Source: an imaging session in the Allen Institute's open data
# When the mouse stops, most inhibitory cells in visual cortex fade, a few rise, and pictures leave an echo

A mouse that stops running keeps seeing the same pictures, but within half a minute the inhibitory cells of her visual cortex behave quite differently. In this recording of 520 of them, the majority faded within seconds of a stop. A small group, mostly near the brain's surface, then climbed slowly to a high level, which it did not reach when she rested before a blank screen. Many cells, especially deeper ones, began to give three beats per picture, the last of them well after the picture had gone.

The pictures were scheduled to be new that day, so responses might have waned with familiarity. They did shrink over the hour, partly because she rested more and partly because responses at rest grew weaker. Whenever she ran again, they were close to full size.

## The circuit and the experiment

Cortical inhibitory neurons fall into a few families, known from other work. Parvalbumin (PV) cells quickly inhibit the cell bodies of excitatory neurons. Somatostatin (SST) cells respond later and inhibit dendrites. VIP cells mainly inhibit other inhibitory cells, especially SST cells. Neurogliaform cells, common in layer 1, spread slow inhibition around them. Here all inhibitory families were targeted with the same calcium indicator, jGCaMP8s. Nothing in the recording identifies a cell's family, and every such assignment below is a guess.

The cells lay in a column of primary visual cortex 400 µm wide, at eight depths from 43 to 323 µm, in one five-month-old female. Each was sampled about 11 times a second. Activity is given as ΔF/F, the fractional rise in fluorescence, where 1.0 is a doubling.

For an hour, one of eight photographs flashed for 0.25 s every 0.75 s. The mouse earned water by licking when the photograph changed, and 3.5% of flashes were left out. Five minutes of grey screen came before and after the task, followed by a 30-second film shown ten times. Her earlier exposure to the photographs could not be checked.

She ran during 44% of flashes and rested during 39%, with the long runs concentrated between minutes 8 and 35. While working she caught 55% of changes (78 of 141) and licked at 2 of 19 sham changes. She cut short about half of all trials by licking early. She stopped working twice: from minute 10 to 16, while running fast, and after minute 47, while mostly resting.

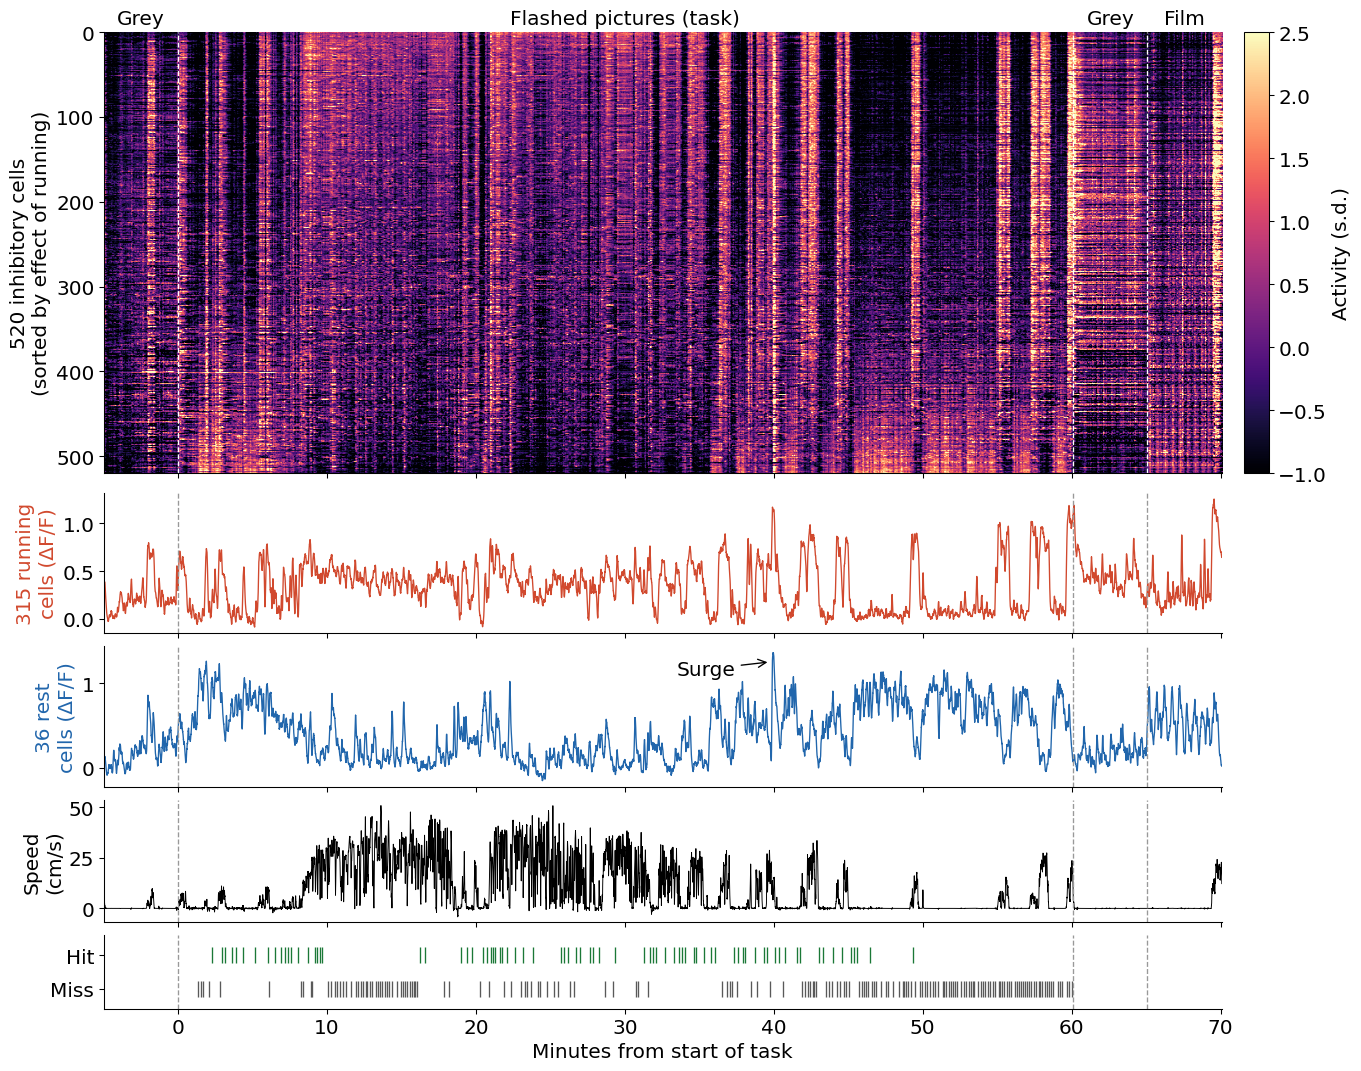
## 1. Most cells signal an active state, more strongly when it is fresh

Running divided the population reproducibly. In both halves of the task, 315 cells (61%) were more active by at least 0.1 ΔF/F during running, and 36 (7%) were less active by that much. I call them running cells and rest cells. Preferences in the two halves agreed closely (correlation 0.92). Running cells were commonest at 241 µm, where they made up 82% of cells.

During the task, running cells averaged 0.10 at rest and 0.51 during running, but they were poor speedometers. Once the mouse had been moving for a while, they stayed near 0.43 whether she walked or sprinted. Recent history mattered more. In the first 40 minutes, at similar speeds, they averaged 0.61 when she had mostly rested for the preceding two minutes, and 0.43 when she had mostly moved. Short bouts in the last 20 minutes reached 0.85, the tall late peaks in the figure above, so the response to a fresh run also grew over the hour. Raw fluorescence showed both effects, and the resting level held steady, so indicator fading explains neither.

After a reward they fell by 0.16 if the mouse broke off a run to drink, but rose by 0.08 if she drank at rest.

Locomotion is known to recruit PV, SST and VIP cells alike during visual stimulation (Pakan et al., 2016). The likely common driver is arousal, carried by acetylcholine and noradrenaline. My guess is that this drive peaks when the animal rouses herself and relaxes once running becomes routine. Adaptation within the cells could produce the same pattern.

## 2. A superficial minority rises during rest

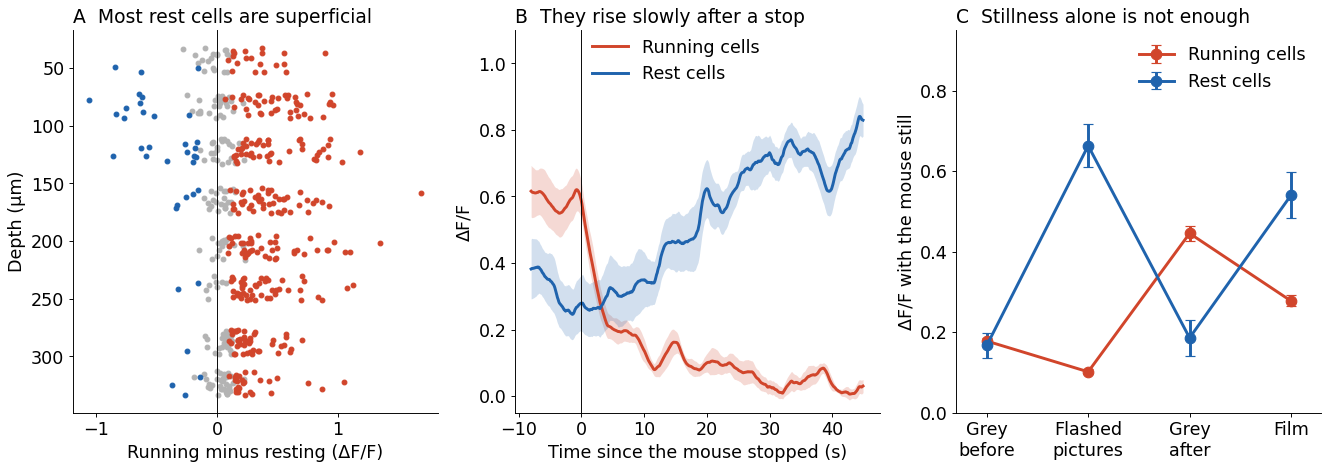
Rest cells averaged 0.23 during running and 0.67 during rest. They made up 13% of cells down to 122 µm and 3% of those deeper. The 16 with the strongest preference all lay in that upper zone, which corresponds roughly to layer 1 and the top of layer 2. Their dimming during running was their own: raw fluorescence fell in 31 of the 36, by a median of 10% across the group, while the surrounding tissue brightened by 5%. The average of all cells still fell at rest, from 0.39 to 0.17.

Over ten long rests, running cells lost half their activity in 3–4 s. Rest cells did little for about 10 s, then climbed from about 0.3 to 0.7 by 30–45 s. They rose in nine of the ten rests. They were also slow to switch off, holding their level through the first 10 s of a new bout of movement.

Stillness alone was not enough. With the mouse motionless before a grey screen, rest cells averaged only 0.16 before the task and 0.19 after it. All 36 were less active in both grey periods than during flashes. When the film began they returned to 0.55. Posture or focus is unlikely to depend so strongly on the screen. Yet the cells could be active without pictures, reaching 0.50 during her one short walk before the task.

Running cells showed the reverse dependence (panel C). In the motionless mouse they averaged 0.18 in the first grey period and 0.45 in the second, close to their running level. Either pictures excite rest cells and hold running cells down, or continuous stimulation lets the cortex settle into a deeper quiet state than a blank screen does.

Molecular work has found superficial subtypes that prefer quiet, synchronised cortex, including some neurogliaform cells and a layer 1 type of VIP cell, as well as PV basket cells (Bugeon et al., 2022). The first two best fit the depth of the rest cells. A simple seesaw, in which running cells hold rest cells down, is not enough. The delay is too long, and although the two groups were weakly opposed at rest (correlation −0.28), they rose and fell together within periods of running (0.73). My guess is that they share excitation, while a slowly building and slowly clearing modulator restrains the rest cells during and after movement.

## 3. At rest, pictures leave an echo

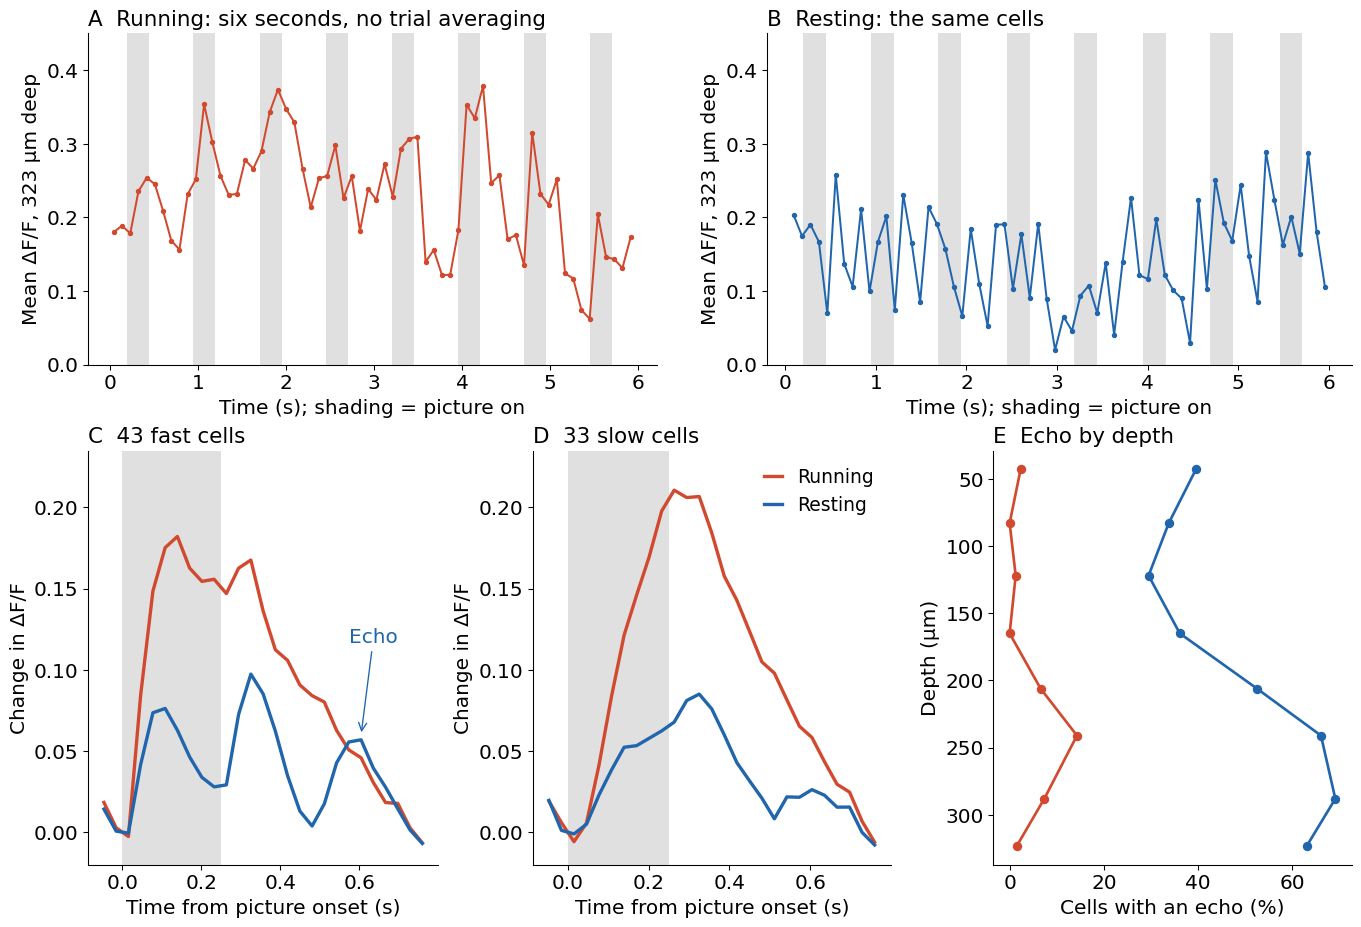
During running, a flash produced one broad, slightly notched response in the population, half grown about 50 ms after onset. During rest, the response broke into three beats, at about 0.10, 0.33 and 0.61 s. The first follows the picture's arrival and the second its removal. The third, the echo, comes after the screen has been blank for a third of a second. Together they make a 4 Hz rhythm, locked to the flashes, that can be seen without averaging trials (panel B).

An echo appeared in 249 cells (48%) during rest and in 20 (4%) during running. It was small and graded, so stricter or looser criteria put the resting share between about 25% and 70%. It occurred in 63% of cells below 200 µm and 33% of those in the upper zone. It emerged about 10 s after a stop and grew over the next half minute. It was present in the first ten minutes, and persisted without wheel movement or licking. The surrounding mesh of inhibitory fibres echoed strongly too, but most echoing cells kept their echo when that signal was subtracted in full.

The rhythm needed a visual push. No echo followed an omitted flash, and some photographs evoked it well while one hardly did. Power at 3–5 Hz during resting flashes was 2.8 times its level during running, but only 0.6–0.8 times that level on the grey screen. During the film it rose again, to 2.6 times, with a peak between 3 and 3.7 Hz. These film-driven waves fell at different moments on each showing (correlation 0.02), which suggests that the circuit supplies its own timing.

Visually evoked 3–5 Hz oscillations are known to reduce the responsiveness of mouse visual cortex (Einstein et al., 2017), and have been tied to the loop between thalamus and cortex (Nestvogel and McCormick, 2022). The echo is probably one rebound of that loop, helped by a flash duration that nearly matches its period.

The ringing cortex still carried the picture. The pattern of activity across cells, which includes calcium lingering from earlier repeats, identified the photograph 97% of the time at rest and 99% during running, against 12.5% by chance. The step added by each individual flash was much less informative at rest, at 38% against 81%. The echo did not predict failure, being no reliably larger before resting misses than before resting hits. It grew alongside the rest cells as a rest lengthened (correlation 0.47), but hardly followed their fluctuations once rest was established.

## 4. Fast and slow cells adapt over seconds, but running responses last the hour

Compared with an omitted flash, a repeated picture excited 237 cells (46%) and suppressed 116 (22%) during running. Excitation was mostly deep, reaching 62% of cells below 200 µm and 25% in the upper zone.

Among 76 strongly picture-driven cells, the speed of response was a stable individual trait. I split them into two groups, although they may form a continuum. The 43 fast cells typically reached half their peak in 60–80 ms, and the 33 slow cells in about 150 ms. Running roughly doubled the peak in both groups. Fast cells were less selective among photographs, scoring about 0.1 against 0.2 on a scale from 0 (all alike) to 1 (one picture only). The echo was distinct in fast cells and faint in slow ones (panels C and D above).

They also adapted differently. When the picture changed and the mouse ran on without a reward, the fast cells' response jumped from 0.13 to 0.23 and was back at 0.12 on the very next flash. Slow cells went from 0.11 to 0.19 and then 0.14, and their overall activity stayed raised for three more flashes.

This resembles the known division between PV basket cells, whose excitatory inputs weaken with use, and SST Martinotti cells, whose inputs strengthen and produce delayed inhibition (Obermayer et al., 2018). Slower calcium handling in the slow cells could contribute to their late rise, weak echo and lingering activity.

Over the hour, the population's average response to a repeated flash fell from 0.042 in the first ten minutes to 0.008 in the last ten. That looks like strong habituation. Yet during running it slipped only from 0.065 to 0.054, and the response to a change stayed at 0.12.

A little under half of the overall loss came from spending more time at rest, when responses are smaller and the preceding echo raises their starting point. Most of the remainder arose within rest, where the response to a repeat fell from 0.018 to about zero, and the response to a change from 0.09 to 0.03. Late rests were longer and came after the mouse had quit, so deeper quiet is a likely cause, but habituation that shows only at rest would look the same.

## 5. When a picture fails to come, most cells keep climbing

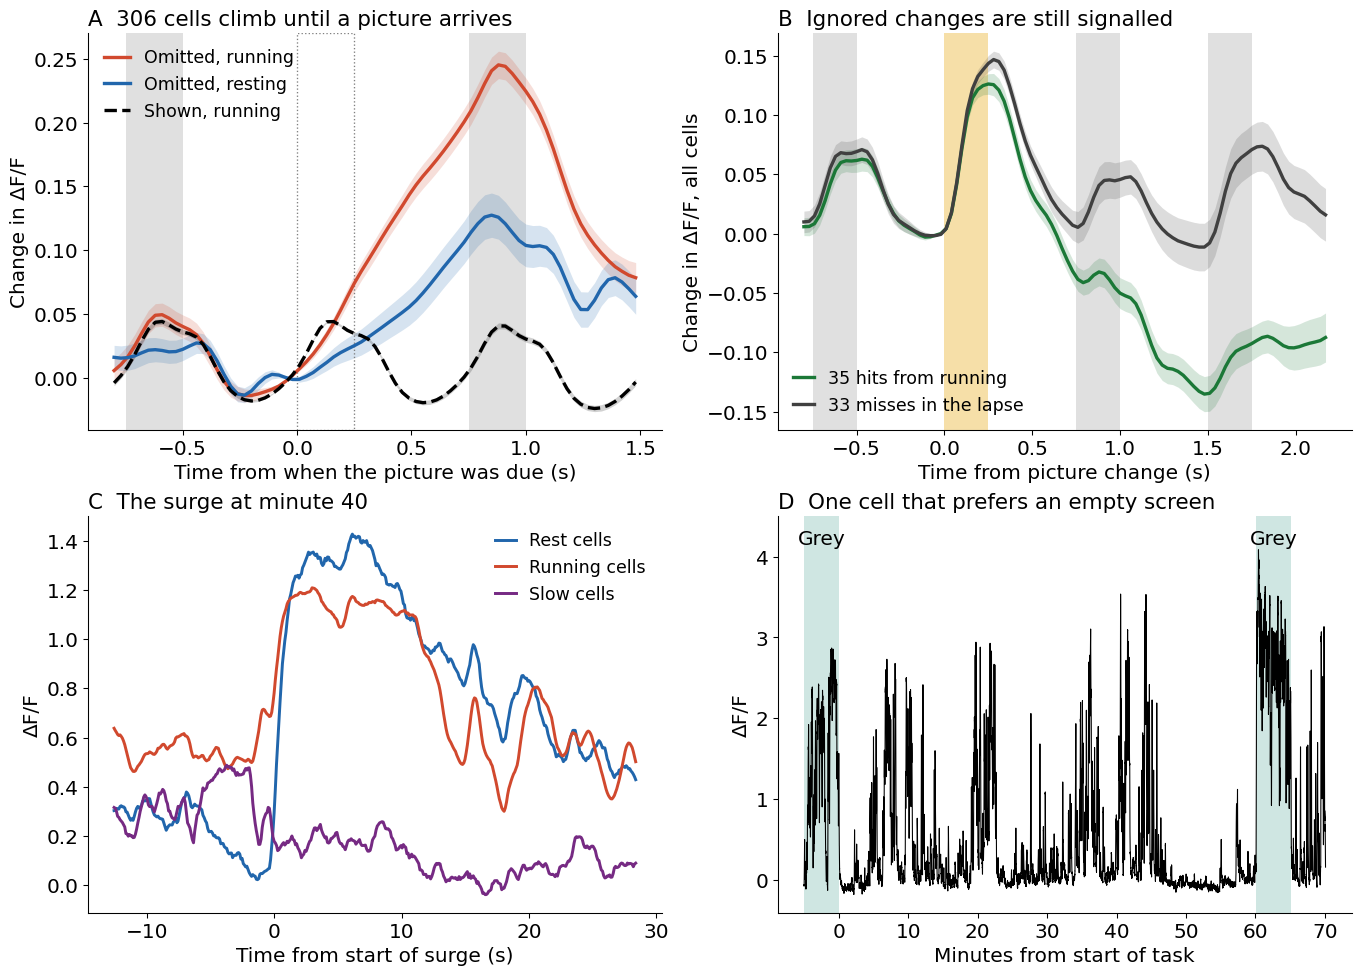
Omitting a flash raised activity in 306 cells (59%) and lowered it in 101 (19%). Climbing cells were commonest in the upper zone (70%), thinned out at 206–241 µm (43%) and became commoner again deeper down (56%). They rose by 0.19 during running and 0.09 during rest (panel A). The rise was undiminished when the mouse kept running and did not lick.

This looks more like release from suppression than surprise. The climb began about 0.2 s before the picture was due, and it began in ordinary gaps too, where the next flash cut it short. It then continued smoothly until a picture arrived. The cells that climbed most were also those most active during minutes of grey screen, relative to flashes, when no picture was imminent (rank correlation 0.59). Electrical recordings in this task have likewise found uninterrupted ramps through omissions, with new pictures as well as familiar ones (Nitzan and Buzsáki, 2025). A contribution from expectation cannot be excluded, since the flash rhythm never varied.

VIP cells, by contrast, have been reported to ramp with familiar pictures and very little with new ones, which excite them instead (Garrett et al., 2020). Here ramps were present in the first ten minutes and showed no growth across the hour during running. Yet the climbing cells were not simply suppressed by pictures. In its first third of a second, a repeated picture suppressed 112 of them and excited 60, compared with an omission. A changed picture tipped this early balance, suppressing 53 and exciting 132. They probably receive both visual excitation and visually driven inhibition, with excitation briefly winning when the picture is fresh. They are also too numerous to be VIP cells alone.

## 6. The cells report changes that the mouse ignores

A change of picture drew a larger response than the preceding repeat in 401 cells (77%), and a smaller one in a single cell. In the lapse between minutes 10 and 16, the mouse ran at about 25 cm/s and missed all 33 changes. Her inhibitory cells responded as strongly as on hits made from running: 0.107 against 0.098 in the first quarter second (panel B above). Their activity separated changes from repeats with a score of 0.98 during the lapse and 0.94 on those hits, where 0.5 is chance and 1 is perfect. The traces parted mainly later, when she stopped to drink.

At rest, responses were larger on hits than on misses, 0.058 against 0.024. Most of those misses came after she had quit, however, and the difference was statistically borderline within the working period.

The change signal probably arises because a different photograph uses inputs that have not yet adapted. During the running lapse the evidence was plainly present in primary visual cortex, so the failure most likely lay in motivation or in the areas that turn evidence into a lick.

## 7. One surge and one unusual cell

At minute 40, the population's activity abruptly doubled, from 0.45 to 0.99, and stayed high for about 12 s (panel C above). In all, 425 cells rose, and 150 reached their highest sustained level of the task. Rest cells leapt from 0.29 to 1.26 although the mouse was still moving, at half her previous speed. The surge began just after an omitted flash and an unrewarded lick, both ordinary events.

Slow cells did not join in. Their flash response fell to a third of its usual size for that photograph, while fast cells kept about three quarters of theirs, so visual input was still arriving. Only 19 cells dimmed in raw fluorescence, and ten of them were slow cells; the other slow cells brightened, so the plotted fall may overstate suppression. A startle-like burst of neuromodulation, driving VIP cells to suppress SST cells, would look like this. But it happened once, its trigger is unknown, and at other times during running the slow cells and rest cells rose together.

The cell with the strongest preference for an empty screen lay at 288 µm (panel D). With the mouse still, it averaged 1.6 and 2.6 in the two grey periods, against about 0.3 during the task and the film. It switched on within about 4 s of the last flash and fell most of the way back within about 3 s of the film's start. It also had unexplained active spells during the task. It is an extreme climbing cell, and the opposite of a rest cell.

## What the session adds

In this one mouse, which inhibitory cells were active, and when, depended on what was on the screen, whether she was moving, and how long she had been moving or still. During the task, rest unfolded in two stages. Running cells faded within a few seconds, and from about 10 s the echo and the superficial rest cells grew together for half a minute. Arousal is inferred here from behaviour, because no pupil measurement was available. Excitatory neurons were not recorded, so what each form of inhibition does to its targets remains to be measured.

